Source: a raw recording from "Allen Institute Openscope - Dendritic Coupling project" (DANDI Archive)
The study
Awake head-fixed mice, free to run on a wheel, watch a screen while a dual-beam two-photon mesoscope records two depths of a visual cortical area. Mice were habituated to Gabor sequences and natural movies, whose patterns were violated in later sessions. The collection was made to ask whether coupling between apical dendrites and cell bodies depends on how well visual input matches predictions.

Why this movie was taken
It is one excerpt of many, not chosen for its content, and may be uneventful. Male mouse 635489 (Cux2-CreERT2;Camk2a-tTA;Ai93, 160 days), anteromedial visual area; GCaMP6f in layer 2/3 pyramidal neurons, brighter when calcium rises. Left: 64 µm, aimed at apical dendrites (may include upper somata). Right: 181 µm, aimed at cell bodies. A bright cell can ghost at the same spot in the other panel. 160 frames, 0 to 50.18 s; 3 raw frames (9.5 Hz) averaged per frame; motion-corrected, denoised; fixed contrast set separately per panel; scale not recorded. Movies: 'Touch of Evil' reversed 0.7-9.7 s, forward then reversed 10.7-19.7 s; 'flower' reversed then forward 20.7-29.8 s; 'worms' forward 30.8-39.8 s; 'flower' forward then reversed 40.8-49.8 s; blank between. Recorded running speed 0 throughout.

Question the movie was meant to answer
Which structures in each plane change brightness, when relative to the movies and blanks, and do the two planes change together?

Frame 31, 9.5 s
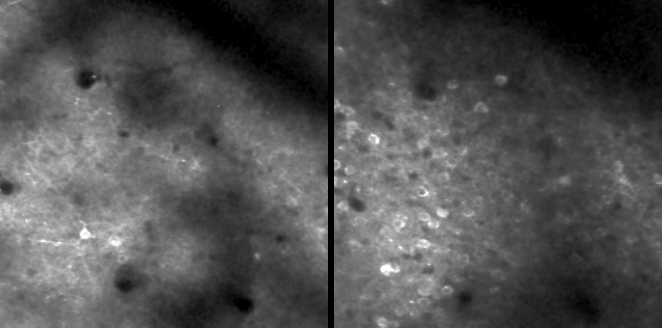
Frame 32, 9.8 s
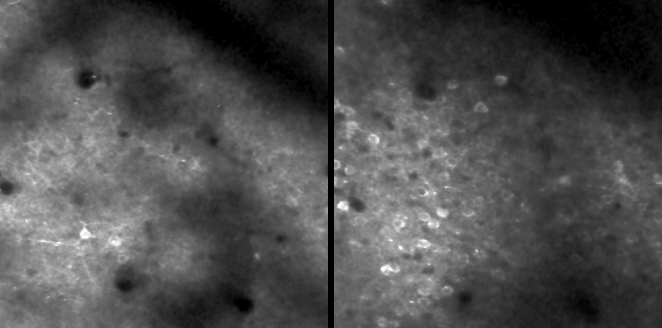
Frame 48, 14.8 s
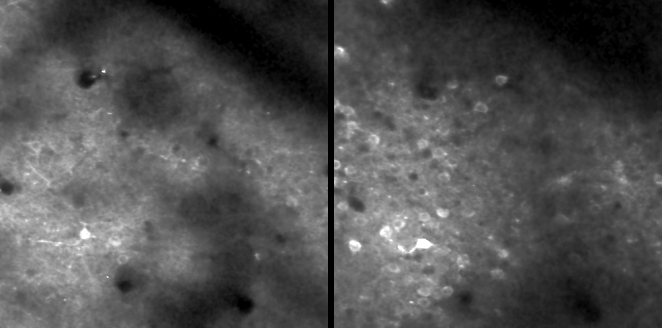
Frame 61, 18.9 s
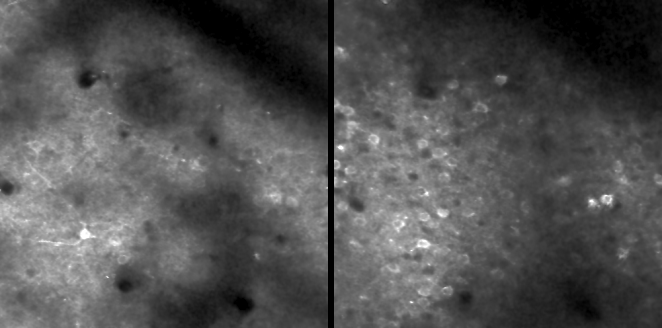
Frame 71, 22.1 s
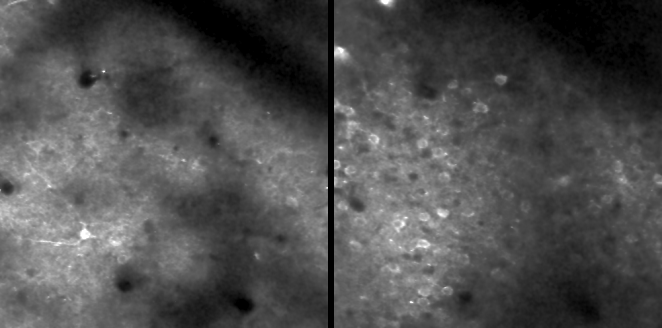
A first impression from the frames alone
Activity tends to gather in the last fraction of a second of the movies, before the blank. Seen: a multi-cell event with a neuropil surge at 9.5 s (blank at 9.7 s), edge somata modest at 19.6 s and bright at 19.9 s (blank at 19.7 s), compact structures at both depths at 29.0-29.4 s (end at 29.8 s), and the large two-depth event starting at 49.5 s (blank at 49.8 s). A strong cluster burst at 14.8-15.1 s also comes just before the likely forward-to-reversed switch near 15.2 s. The 39.8 s ending is an exception: the neuropil was already falling. Different cells take part each time, so one scene-tuned cell does not explain it. Inference: in a mouse habituated to these movies, fixed durations could allow temporal anticipation. Closing-scene drive, slow rhythmic state changes, or selecting a few coincidences after the fact are equally open.

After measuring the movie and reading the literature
Bursts before film endings, in one recording only
In one 50-second recording more visual-cortex structures than usual lit up in the last second of the film clips, but this was not seen in any of four other recordings of similar clips (4 of 20 endings above average), so coincidence is likelier than anticipation of the ending, although one recording cannot settle it.

First, what could not be tested or came out against my reading. The remaining trials of this session, films of altered length, pupil and face signals were not available. And within this one recording the first reader's pattern is stronger than I would expect from chance alone: 5 of 5 endings have an onset rate above average (2.22, 1.36, 2.05, 1.06, 3.88; p=0.0065), and the excess survives leaving out any single ending (at least 1.67), removing structures found at the same spot in both depths (2.18), and shifting frame times (1.48-2.30).

What is seen. Cell bodies and dendrite-plane structures in mouse area AM brighten in bursts at 9.5, 18.9, 29.3 and 49.5 s, shortly before blanks. Different structures take part each time. Mean brightness, the neuropil proxy, is not raised on average in that second, and the edge cells of the 19.7 s ending are bright mainly in the blank. Seven of eleven population bursts fall elsewhere in the recording.

Why I doubt the link to endings. The window was chosen after watching; allowing other phases or windows gives p=0.105-0.22, and dropping the last ending gives p=0.07 at the main threshold, though 0.039 at a stricter one. Most importantly, 0 of 4 other natural-film recordings show it: ratios 0.74, 0.73, 0.43, 0.45, with 4 of 20 endings above average. An excess of this size planted into all four would have been detected (1.37, p=0.017), but in single recordings it was detected in only 1 of 4, so the same-mouse absence alone is weak. One contrary signal remains: deep-plane brightness before endings is raised in rec_15985607 (p about 0.01, 1 of 10 plane tests). The Gabor recording, without endings, is at 1.05.

I conclude that chance alignment of sparse bursts is likeliest (about 75%). The triggers of the bursts, whether scene, gaze or arousal, are untested, and the claim covers only these five recordings from four mice.

Could processing have made it? Motion is negligible in plane and screen light is not seen. Three-frame averaging blurs timing but cannot create bursts. Excerpting five endings from a long session is the main weakness. The depths share mean signal (r=0.89) and are not independent.

In print, the nearest paper opened is PMC10849505, expectation-timed activity in V1; PMC13496207 finds ramping without prediction; PMC8397750 describes sparse timed episodes in a film. No source paper was found. What is left as new is one unrepeated excess.

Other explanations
1. Learned temporal anticipation of the ending, about 5%. For: 5 of 5 endings in this recording. Against: 0 of 4 replicates with the same 9 s film and 1 s blank, including a forward-only recording. The deciding tests (films cut short or lengthened; all trials of this session; naive mice) could not be run.

2. Closing-scene drive, about 12%. For: cortical cells fire in sparse, timed episodes in films (PMC8397750). Against: the same 'flower' forward-then-reversed film in the same mouse two days later gave 1.34 left and 0.95 right at its end, against 5.23 and 2.52 here, and the onset time-courses correlate at only r=0.17. That is one pair of trials, cells were not matched across days, and gaze is unknown.

3. Arousal or twitch locked to endings, about 5%. For: mean brightness of the planes moves together, r=0.89. Against: no ~10 s rhythm (autocorrelation 0.05 and -0.02 at lags 32-33), running zero. Pupil and face not available. Unlocked arousal belongs to the chance explanation.

4. Artefact of imaging or processing, about 3%. In-plane motion is excluded. Darkest pixels drift slowly without following film edges. Co-located structures do not make the excess. Axial motion was not tested directly. Three-frame averaging (0.32 s) blurs onset times but cannot create bursts; the authors' denoising could smooth them and was not testable. Excerpting matters most: five endings from about 480 of 37,409 raw frames is a small sample.

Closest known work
Nearest: PMC10849505 (opened, passages). Same: passive mice, repeated visual stimuli of fixed duration, L2/3 imaging; raised activity at the time of an expected omitted element, and some cells ramping to the end of the gray period. Differs: V1, 250 ms gratings, many trials; its gray-period ramp was present at baseline and did not change with training.

PMC13496207 (opened, passages). Same: L2/3, passive, activity rising before a predictable event. Differs: rises before stimulus onset with 0.2 s audiovisual stimuli; judged intrinsic and not predictive, present in naive mice.

PMC8397750 (opened, passages). Same: mouse L2/3 and a 'Touch of Evil' clip, sparse timed episodes with unstable gain. Differs: V1, 30 s clip, stability over weeks.

PMC10860604 (opened, passages). Same programme and compartments; different stimuli and question.

PMC7043888 (not opened, abstract opening only). VIP cells and familiar images.

Left as new: only an end-of-film excess in AM in one recording, which did not repeat.

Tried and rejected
Windows of 0.7-2.0 s before the end and into the blank; thresholds 4-8 SD; circular shift, block shuffle, leave-one-ending-out, phase scan, frame-time offsets, removal of co-located structures. Wider window: 1.6 s gives 1.81, p=0.0025 here but 0.68 in the replicates. Gabor recording with the 2 s window reached p=0.046 at 5 SD with no endings present, so nominal p values of this size occur without any ending. First planted-signal test was too small and was redone. The detector is permissive: 56 and 130 negative peaks pass the same criterion, so some weak onsets are noise; 8 SD gives the same result. About 10 s rhythm not found. Screen-light leak not seen. Other contrary items: after-end brightness raised in the same-mouse replicate (+1.55% and +0.97%, p 0.02-0.04) and after-end left onsets raised in rec_15985607 (1.85, p=0.03).

